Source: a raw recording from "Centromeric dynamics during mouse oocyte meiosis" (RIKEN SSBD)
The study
Confocal time-lapses of mouse oocytes in meiosis, on SUMO, PIAS ligases (SUMO ligases), Sgo2 and PP2A at centromeres, and on centromeric cohesion.

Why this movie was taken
It is one of several recordings of oocytes expressing dominant-negative PIAS tethered to kinetochores through CENP-C, with a Rec8 fragment as linker. Here the linker is, by its name, non-cleavable; sister files use a cleavable one. The pairing was presumably meant to compare a tether that separase can cut with one that it cannot. Left: green is mNeonGreen on the fusion, magenta is H2B-mCherry (chromosomes), a maximum projection of 10 planes 2.6 µm apart, so depth is lost. Right: transmitted light, middle plane only. 0.119 µm per pixel, field 30 µm. 161 frames about 5.86 min apart, 0 to 937.1 min; the stage at the first frame is not recorded. Images are smoothed, with fixed contrast per channel, so weak green may be mostly background; bleaching is uncorrected. Four frames are missing and black. Whole-field jumps are probably re-centring.

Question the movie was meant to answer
With the non-cleavable linker, where is the fusion signal over time, and how do the chromosomes behave during meiosis?

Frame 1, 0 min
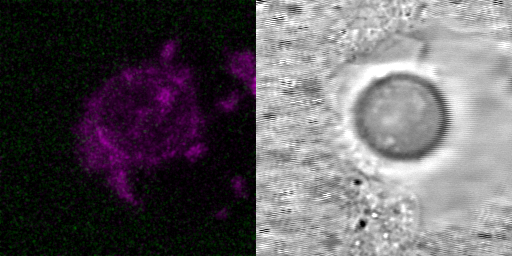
This is a mouse oocyte still in prophase I, before its nucleus (the germinal vesicle) breaks down. The smooth sphere about 10 µm wide in transmitted light is its nucleolus-like body. H2B-mCherry shows chromatin wrapped around that body, with a strand and several clumps extending into the nucleoplasm, so this is probably the surrounded-nucleolus configuration, which in other work is typical of transcriptionally quiet, meiotically competent oocytes. The clear area beside the sphere, free of cytoplasmic granules, suggests that the nucleus is still intact, although the envelope is not fully in view.

When meiosis resumes, the chromatin should condense into bivalents held together by Rec8 cohesin distal to crossovers. At anaphase I separase cuts arm Rec8, while Sgo2 and PP2A protect the centromeric pool so that sister chromatids stay paired until meiosis II. SUMO ligases of the PIAS family are being tested as regulators of this centromeric system. Here CENP-C should carry dominant-negative PIAS to kinetochores through a Rec8 linker that separase presumably cannot cut, so the fusion would be expected to stay there through anaphase I.

The mNeonGreen fusion forms no centromeric foci yet: its signal is scattered speckle like background. Too little may have accumulated to detect, so its absence from centromeres is not established.

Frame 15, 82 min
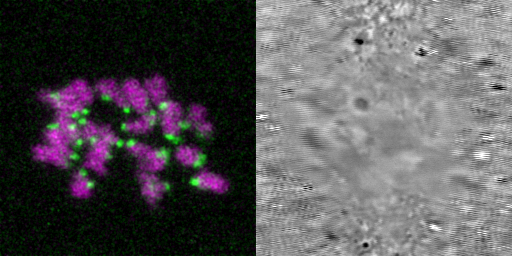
The oocyte has resumed meiosis and broken down its germinal vesicle. At 29 min the nucleus was still a clear, sharply bounded sphere about 25 µm wide. By 53 min the nucleolus-like body had shrunk to about 7 µm with a ragged edge, while H2B-mCherry chromatin tightened around it. By 59 min the sharp nuclear boundary had gone, by 64 min only a sphere about 2 µm wide remained, probably a nucleolar remnant, and by 70 min the chromatin had condensed into stubby bodies, presumably bivalents. In other work, rising CDK1 activity drives all these steps.

The mNeonGreen fusion marked no foci at 53 min, a few faint ones at 59 min and many by 64 min; they go on brightening to 82 min, when they are discrete spots at chromosome edges and tips, as expected for telocentric mouse centromeres. An onset within one frame of boundary loss argues against slow accumulation alone. Breakdown probably let cytoplasmic fusion reach kinetochores, or M-phase kinases enabled binding. Many foci now face the interior of the chromosome cluster, perhaps reflecting early contact with spindle microtubules, which are unlabelled.

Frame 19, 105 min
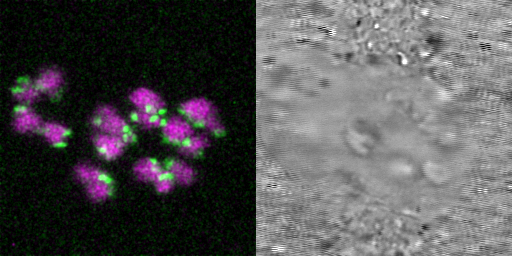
The oocyte is in early prometaphase I: its bivalents are separating from one another and moving around, but have not aligned. The crowded chromosome cluster of 82 min loosens by 94 min into smaller, clearer bodies. By 105 min four of these lie apart from the main group, with others regrouped, in a field little wider overall. Fewer than the expected 20 bivalents can be told apart, because they overlap in the projection or lie outside the imaged depth. In other mouse oocytes, chromosomes individualise as a ball of microtubules grows among them. That probably drives this spreading, though the spindle is unlabelled here.

The CENP-C fusion stays on centromeres throughout. Many foci face gaps between chromosomes, but some of the separated group's foci face outward, so the interior bias noted earlier is not general. Several bodies carry foci bunched on one side, consistent with bivalents not yet pulled to opposite poles. Separase should still be inhibited, so this retention does not test the linker.

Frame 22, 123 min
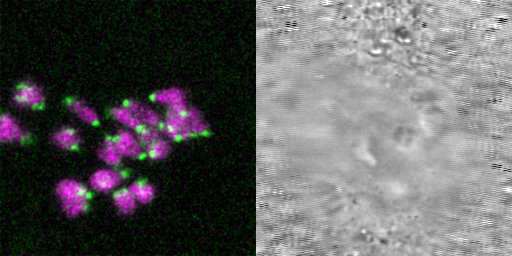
The oocyte is still in prometaphase I, but some bivalents now look stretched between their two pairs of sister kinetochores, the first hint of opposing spindle forces. By 117 min, slim bivalents carry CENP-C fusion foci at opposite tips. At 123 min the clearest, lying apart from the main group, is about 4 µm long between foci. Such stretching would require homologues still linked by chiasmata and arm cohesion, though rotation into the projection plane could also reveal both ends.

Attachment appears uneven: the large paired body at the cluster's lower edge keeps its foci on one side throughout, while neighbouring bivalents regroup and no plate forms. In other mouse oocytes, kinetochore attachments are repeatedly corrected for hours before stable bi-orientation, so this stretching may be temporary. Some elongated bodies lie roughly parallel, possibly reflecting an emerging spindle axis.

The fusion remains at centromeres, but with no anaphase its linker is still untested. One separated bivalent now partly leaves the field.

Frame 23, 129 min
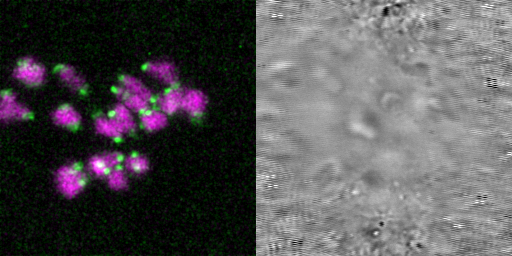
The oocyte remains in prometaphase I, and its chromosomes keep rearranging without forming a plate. The slim bivalent travels about 2 µm relative to its neighbours, beyond the shift of the whole field, yet keeps its tilt and its 4 µm spacing between CENP-C fusion foci. That persistence makes real tension across linked homologues more likely than a passing rotation. Moving without shortening suggests opposing pulls that are not yet balanced at an equator.

The bivalent at the field edge now shows foci at two ends along a similar diagonal, as do the elongated central bodies. This modestly supports an emerging spindle axis, though the spindle is unlabelled.

Elsewhere, the crowded group on the far side separates into clearer bodies, and one of the lower bodies moves away from its neighbour. The large paired body still has its foci on one side, so progress toward bi-orientation probably differs between bivalents. The fusion stays at centromeres; before anaphase, this says nothing about cleavage.

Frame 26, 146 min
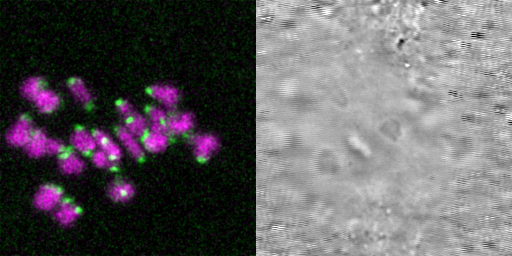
The oocyte is still in prometaphase I, but its bivalents are starting to gather into a loose row, with many now pointing the same way. Between 129 and 146 min, two of the lower bodies move roughly 5 µm relative to the slim bivalent and join the main group. Congression along spindle microtubules would explain this, although drift in the microtubule ball is possible. In other mouse oocytes, chromosomes form a belt around the young spindle before aligning, and this row may be one.

By 146 min a second slim bivalent is clear in the centre, about 4 µm between its CENP-C fusion foci and nearly parallel to the first. Their shared tilt across the row strengthens the case for an emerging bipolar axis.

Alignment remains incomplete: several bodies lie well off the row. The large lower body now has a smaller neighbour beside it, so it may have been overlapping bivalents, weakening my earlier reading of its one-sided foci. The fusion stays at centromeres, with no anaphase yet to test the linker.

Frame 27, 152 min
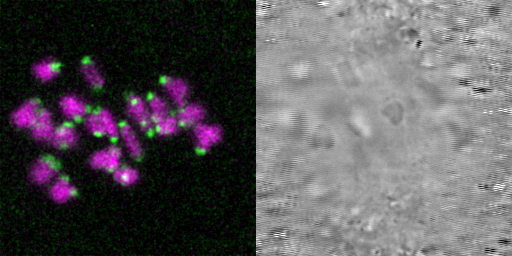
The oocyte is still in prometaphase I, and its loose row of bivalents is being reshuffled rather than tightened. In the upper pair of bodies, one stays at the margin while the other has probably moved about 3 to 4 µm into the row, though its identity is inferred from position. A small body under the central group drops away from the row and now lies against the previously isolated lower body. Such two-way traffic fits kinetochores still gaining and losing attachments, and makes the row less stable than I suggested.

The two slim bivalents keep roughly 3.5–4.5 µm between their CENP-C fusion foci and stay nearly parallel, turning only about 5° between frames. Their parallel tilt fits a shared spindle axis, but so small a turn adds no further support. The lower-edge pair still carries its foci mainly on the row-facing sides, so bi-orientation there remains unproven.

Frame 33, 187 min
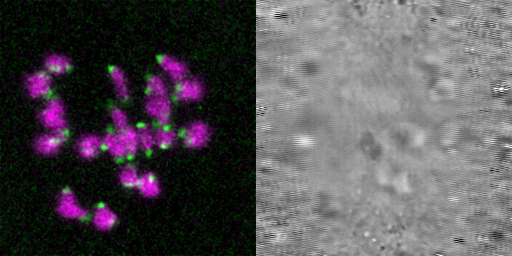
The oocyte is still in prometaphase I, and its bivalents have spread from the loose row into a wider arc around a central group. The row breaks up by 170 min. Four bodies then form a column along one flank, and others sit on the opposite flank and below.

Most flanking bivalents keep their CENP-C fusion foci facing inward and their chromosome arms outward. This revives the interior bias I discounted at 105 min. It fits chromosomes lying on the surface of a microtubule ball or young spindle, as in the prometaphase belt described in other mouse oocytes. The row may have been that arrangement seen at another tilt, though microtubules are unlabelled.

Stretching is not stable everywhere: the isolated slim bivalent stays about 3–4 µm between foci, whereas the central one is lost in the crowd after 170 min. Correction of attachments or overlap could explain that. The fusion stays at centromeres, and no anaphase has tested the linker.

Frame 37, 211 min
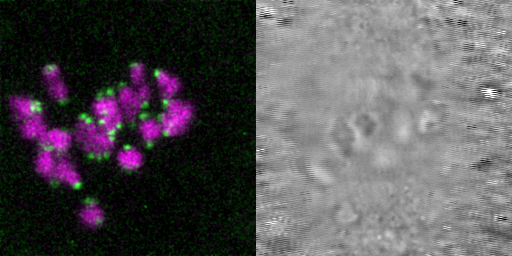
The oocyte is still in prometaphase I, but more bivalents are coming under opposing spindle forces and moving toward a shared band. An upper flank bivalent, compact with an inward CENP-C fusion focus at 187 min, is elongated by 205 min, with foci at both ends about 4 µm apart at 211 min. That fits a change from side-on attachment to bi-orientation, although tilting into view could contribute. At 205 min it and three other upper bivalents are stretched with similar tilts, strengthening the case for one bipolar axis.

Outlying bivalents also draw inward: a lower one joins the flank group by 205 min, while one of the lower pair and the slim bivalent probably enter the central group by 211 min. There, foci now line both the upper and lower edges, as expected if homologous kinetochores face opposite poles. The band is still crooked and one bivalent stays well outside it, so alignment is incomplete.

The fusion remains centromeric, its linker still untested.

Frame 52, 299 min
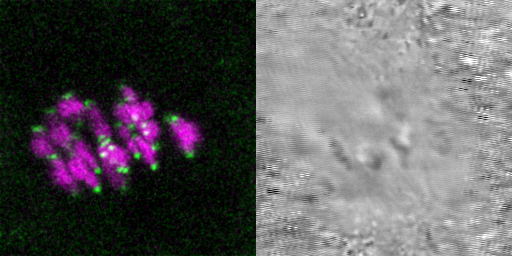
The oocyte has moved from early to late prometaphase I: its scattered bivalents have congressed into one band, and most now lie along a shared axis. The main gathering runs from 223 to 258 min. At 240 min parallel bivalents already fill the centre while two lie far outside, above and below. By 258 min neither is isolated, so they probably joined the band, although departure from the imaged depth is possible.

CENP-C fusion foci line both long edges by 258 min, and the separate bivalent at 299 min spans about 4.5 µm between opposite foci. This fits homologous kinetochores pulled toward opposite poles and resisted by chiasmata and arm cohesion, which strengthens the bipolar axis inferred earlier.

The band is not yet a tight plate. It bends, tilts and reopens, and at 299 min some foci remain mid-band, from staggered bivalents or overlap in projection. Homologues stay joined and the fusion stays centromeric, so the linker remains untested.

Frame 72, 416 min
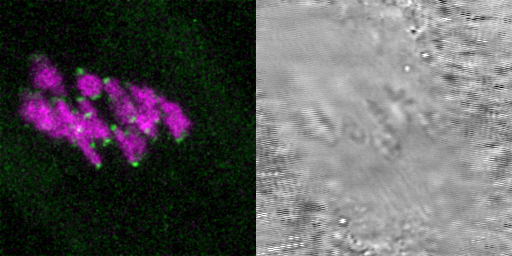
The oocyte holds its bivalents under opposing pulls in late prometaphase I but has not drawn them into a tight plate. The band stays about 19 µm long while tilting and opening gaps. At 357 min and later, most bivalents run parallel, and at 416 min one spans about 5 µm between CENP-C fusion foci at opposite ends. Bi-orientation is therefore widespread, but balance at the equator is not.

One body lies clear of the band at 398 min. By 416 min a body nearer the band carries foci at both ends; if it is the same one, it was recaptured. Transmitted light now adds support for a spindle: granule-free cytoplasm with faint streaks runs roughly along the bivalents' axis.

In other mouse oocytes, anaphase I usually comes many hours after nuclear breakdown, so this is not evidence of delay. The foci as a group weaken by roughly a quarter between 299 and 416 min, while diffuse fusion-channel signal in the cytoplasm rises and H2B-mCherry holds steady. Bleaching alone would not do that; turnover at kinetochores may contribute. With separase presumably still inhibited, this loss is not cleavage. Homologues remain joined, leaving the linker untested.

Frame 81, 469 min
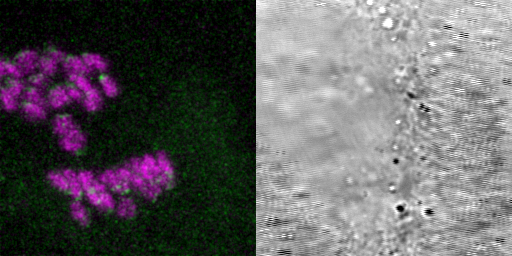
The oocyte has entered anaphase I. At 463 min the bivalents still form one ragged band, with one body lying just outside it, yet by 469 min there are two chromosome groups with centres about 13–14 µm apart. So abrupt a split along the bivalents' axis fits separase cutting arm Rec8 and spindle forces moving homologues poleward. This came nearly 7 h after nuclear breakdown, without a tight plate; in other work, rare misaligned bivalents do not stop the first division in mouse oocytes (PMC3898714).

One body, about 4–5 µm long, remains between the groups with faint CENP-C fusion signal at both ends. It is probably a late-separating bivalent, perhaps the misaligned one, or a laggard; whether the tethered PIAS contributes is unknown.

The linker's test has begun, from a low start: the foci had already lost about half their prometaphase contrast before the split. Some persist on separated chromosomes, but they drop by a further fifth in this one step. Depth, bleaching, reduced binding or partial cleavage could explain that. Other oocytes with the cleavable linker lose focus contrast at the same step too, so dimming by itself does not read out cleavage. Sister cohesion cannot be judged here.

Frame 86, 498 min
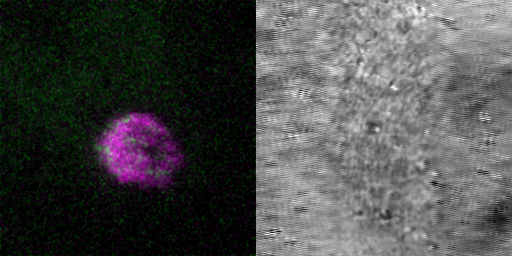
The oocyte has completed anaphase I segregation. The two chromosome sets go from about 13–14 to roughly 22 µm apart between 469 and 474 min, continuing at about the pace of the first split, probably through spindle elongation as well as poleward pulling. By 474 min a small body trails each set on the side facing the other, so the body left between them was probably a late-separating bivalent whose homologues then parted, rather than a lasting laggard.

One set then packs into a ring about 12 µm across and by 498 min into a 9–10 µm mass where single chromosomes blur together, as in telophase I. The other set leaves view. At 480 min it lay beneath a curved boundary in transmitted light, perhaps the forming polar body or furrow; extrusion is not established.

CENP-C fusion foci persist, faintly, about 30 min after anaphase began, many on the rim away from the partner set, as expected if centromeres lead. Their contrast fell by about a third from 469 to 474 min, when H2B-mCherry also dimmed, so depth accounts for part of it. Persistence fits an uncut linker but does not show it, because an oocyte with the cleavable linker also kept faint foci at this stage.

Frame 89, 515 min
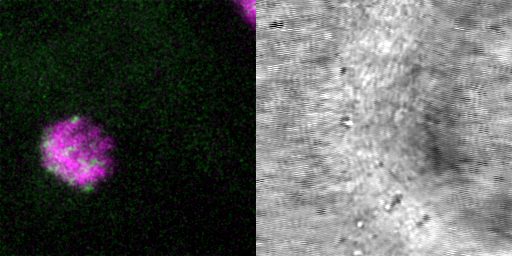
The oocyte is still in a telophase I-like state, keeping its homologue sets well apart with one packed tightly. The visible set shrinks slightly, from about 10 to 8.5–9 µm across, and its H2B-mCherry brightens by more than a quarter, mostly on the side away from its partner. Both fit tighter packing, although rotation or focus could contribute. The edge of what is probably the partner set returns to view at 515 min, putting the two centres at least about 26 µm apart, beyond the 22 µm at 474 min. No chromatin lies between them, which supports the earlier view that no lasting laggard remained. Polar body extrusion is still not established.

CENP-C fusion foci become clearer from 510 min, mainly along the far rim and the lower part of the mass, but the same channel also brightens diffusely across the packed chromatin. Because H2B-mCherry rises in step, crowding and depth probably explain most of the gain, without needing fresh binding. Retention about 45 min after anaphase onset is compatible with an uncut linker. It is not diagnostic: of two oocytes with the cleavable version, one lost clear foci by this stage and the other kept them.

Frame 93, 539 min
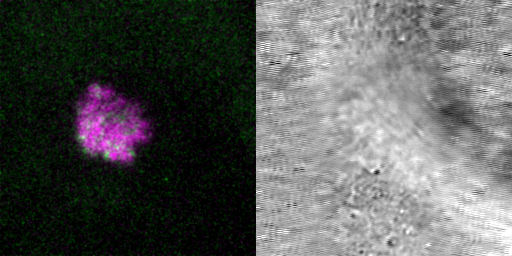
The oocyte's retained-in-view chromosome set has stopped compacting and begins to loosen, about 70 min after anaphase I began. The smooth, rounded mass of 515 min gains a notch at its lower edge by 527 min. By 539 min it has lobes at both ends, measures roughly 9–9.5 µm across, up from about 8–9 µm, and its H2B-mCherry is somewhat dimmer. In other mouse oocytes, chromosomes pass from telophase I into meiosis II without an interphase, so this may be the first step toward prometaphase II. Rotation could contribute, and individual chromosomes are still not resolved.

The partner set leaves view after 521 min, mainly because the whole field shifts. The granule-free cytoplasm on the partner's side may hold remaining midzone microtubules, but extrusion is still not established.

CENP-C fusion foci persist on the far and lower rims, including the lower lobe, though some are weak. Their contrast is steady over this interval, so nothing is being lost abruptly. That is compatible with an uncut linker, without excluding partial loss or rebinding, and a cleavable linker can look the same at this stage.

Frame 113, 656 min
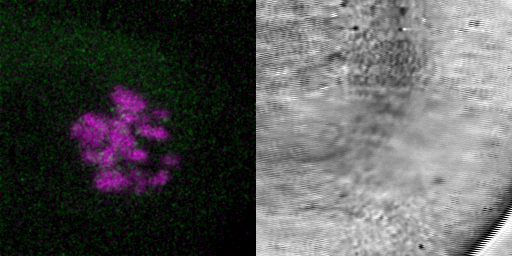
The oocyte has probably moved straight from telophase I into prometaphase II: its packed chromosome set breaks apart, scatters, then partly gathers again. The set loosens into lobes about 12–14 µm across by 556 min. By 580 min separate chromosomes spread over about 15 µm, with one several µm beyond; others, at the opposite field edge at 580–586 min, may belong to the partner set. The first outlier stays about 14–16 µm from the set's centre until 603 min, then covers about 6 µm in one frame interval and has rejoined by 615 min. By 638 min most chromosomes form a ragged band, but at 656 min the set is an uneven cluster about 13 µm across, not a plate.

Granule-free cytoplasm surrounds the chromosomes from 580 min, which fits a re-forming spindle. Scatter and recapture suggest attachments being rebuilt, and oocytes with the cleavable linker scatter similarly here, so scatter is not particular to this tether. Prematurely separated sisters could also scatter, and neither sister pairs nor chromosome number can be resolved.

CENP-C fusion foci fade within about 20 min, as the mass opens between 545 and 562 min, to sparse, uncertain signal. H2B-mCherry dims by about a quarter over the same minutes, so unpacking explains much of the drop. Loss this long after anaphase I does not point to separase cleavage, but retention can no longer be claimed confidently.

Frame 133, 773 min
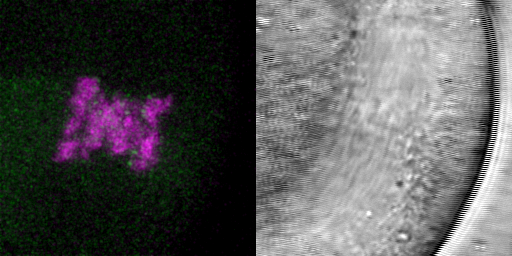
The oocyte has probably advanced from prometaphase II toward a metaphase II-like state: its scattered chromosomes congress into one band, although not a tight or stable plate. By 697 min most chromosomes form a band about 12–14 µm long. From 674 min one body, about 4 µm long, lies several µm off its face, like a chromosome attached mainly to one pole, and a smaller body sits between it and the band until 709 min. The smaller one has rejoined by 715 min. The larger touches one end of the band by 756 min, and by 773 min it has probably merged, suggesting recapture.

The band turns by roughly 70–90° between 697 and 756 min, mostly from 709 to 738 min, and the fibrous streaks in the granule-free cytoplasm turn with it. Band and streaks stay nearly perpendicular, so the whole spindle probably rotated and now lies roughly parallel to the nearby cell surface, as in other mouse metaphase II eggs; turning of the whole oocyte could contribute.

Alignment does not hold: by 773 min chromosomes project toward both poles at the band's corners, and it has thickened from about 8 to 10.5 µm. Most chromosomes staying together fits cohered sisters under opposing pulls, without excluding some premature separation. CENP-C fusion signal remains only as sparse, faint spots, so its retention stays uncertain.

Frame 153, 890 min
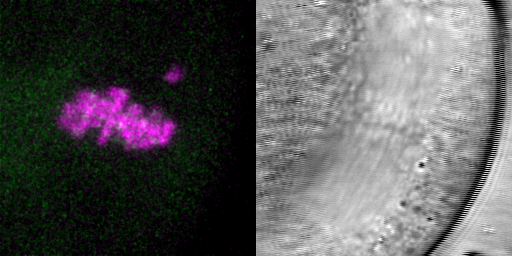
The oocyte remains in a metaphase II-like state, with its chromosomes drawing into a tighter band but not all holding their place. At 791 to 814 min, bodies project several µm from both faces or lie just off them, and at 832 min the band nearly parts into unequal groups. A body about 3 µm long lies detached beyond the lower face at 838–843 min and is back, or out of view, when the band closes at 849 min. By 890 min most chromosomes form a band about 14 µm long and 6–7 µm wide, down from over 10 µm wide. In other mouse eggs attachments are stable by the end of prometaphase II (PMC6680117), so this back-and-forth suggests that the oocyte has not fully settled into metaphase II.

Another body, about 2–3 µm long, leaves the same end of the band at 879 min, lies at least 5 µm clear toward one pole at 884 min, and has come back to about 3–4 µm by 890 min. Its small size allows a prematurely separated chromatid, but a sister pair pulled to one pole or seen end-on would look similar.

Streaks in granule-free cytoplasm still cross the band, consistent with a bipolar spindle. No anaphase II occurs, as expected for unfertilised-egg arrest. Faint fusion spots sit at some chromosome tips at 773–791 min but are barely detectable by 890 min.

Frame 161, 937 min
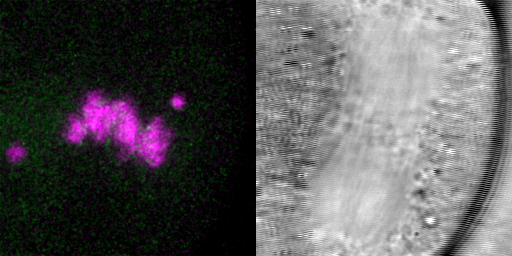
The oocyte ends the recording still in a metaphase II-like state, with chromosomes repeatedly leaving and rejoining the band, so the tightening I saw at 890 min did not last. The small outlier nears the band at 896 min, seems to join its end from 908 to 920 min, then lies free again on the same side by 931 min. Another projection extends toward the opposite pole from 914 to 931 min and is largely drawn in by 937 min, when the band is bent and lobed. Unstable attachments would explain this, perhaps including chromatids without cohered sisters.

A second body, about 2–3 µm wide, now lies about 4 µm clear of the band's other end, probably outside the spindle. Glimpsed at 914 and 925 min, it may have drifted in and out of the imaged depth. Misplaced chromosomes thus look more likely, but premature sister separation remains unproven.

No anaphase II follows. The tether did not visibly prevent homologue separation, and fusion foci outlasted anaphase I, but none is now reliably detectable.

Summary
The oocyte resumed meiosis and probably reached a metaphase II-like state. It began in prophase I, with chromatin around its nucleolus-like body (0 min). The nuclear boundary had gone by 59 min, and by 64–70 min chromatin had condensed and the CENP-C fusion marked centromeres. Bivalents scattered and regrouped while many became stretched, fitting spindle pulls resisted by chiasmata and arm cohesion (105–211 min). They congressed by 258 min into a ragged band that never became a tight plate.

Homologues split between 463 and 469 min and were about 22 µm apart by 474 min, as expected when separase cuts arm Rec8. The set kept in view compacted to 515 min, loosened from 539 min, scattered around 580 min and formed a band by 697 min, without visible return to interphase. Chromosomes kept leaving and rejoining that band to 937 min, and no anaphase II occurred, as in unfertilised eggs. Polar body extrusion was never established.

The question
The movie answers this partly. Fusion foci are undetected at 0–53 min, appear at 59–64 min, and sit at centromeres through meiosis I (146, 299 min). They lose about half their contrast before anaphase I while diffuse cytoplasmic signal rises, so neither separase nor bleaching alone explains that. They drop again at 469–474 min, persist faintly in the packed set to about 545 min, then sink to uncertain signal as it opens by 562 min, when H2B-mCherry dims too. Persistence fits an uncut linker but is not diagnostic: one oocyte with the cleavable linker also keeps telophase foci, another does not, and both show the same drop at anaphase. Rebinding or partial cleavage remains possible.

The tether did not visibly block homologue separation (463–474 min), but alignment was ragged in both divisions. Outcomes vary between oocytes with either linker: among those compared, one non-cleavable and one cleavable oocyte never separated homologues, and both dividing cleavable ones scattered after anaphase I. Whether tethered PIAS caused the raggedness, or affected sister cohesion, cannot be judged: there is no tether-free control, and sister pairs are unresolved.

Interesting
First, two small bodies, each about 2–3 µm wide, lie off the metaphase II-like band at 937 min. They could be prematurely separated sisters, suggesting weakened centromeric cohesion, or misattached sister pairs. I am confident they are off the band, but not what they are; another non-cleavable oocyte ends with one compact plate, so the linker alone does not dictate this. In other mouse eggs metaphase II attachments are stable (PMC6680117), which makes the repeated excursions unusual. Chromosome spreads with centromere counts, compared with controls, would test this.

Second, anaphase I began with a ragged band and one body outside it. The checkpoint may tolerate a few poorly aligned bivalents, as other work suggests (PMC3898714), or tethered PIAS may weaken it. The raggedness is clear, its cause unknown. Mad2 and securin imaging in oocytes with and without the tether would help.

Third, centromeric foci appeared between 53 and 64 min, as the nuclear boundary broke down. Kinetochores may gain access to cytoplasmic fusion, or M-phase kinases may license binding. The timing is secure, the mechanism a guess. Adding a nuclear-localisation signal, or inhibiting CDK1 after breakdown, could separate these.

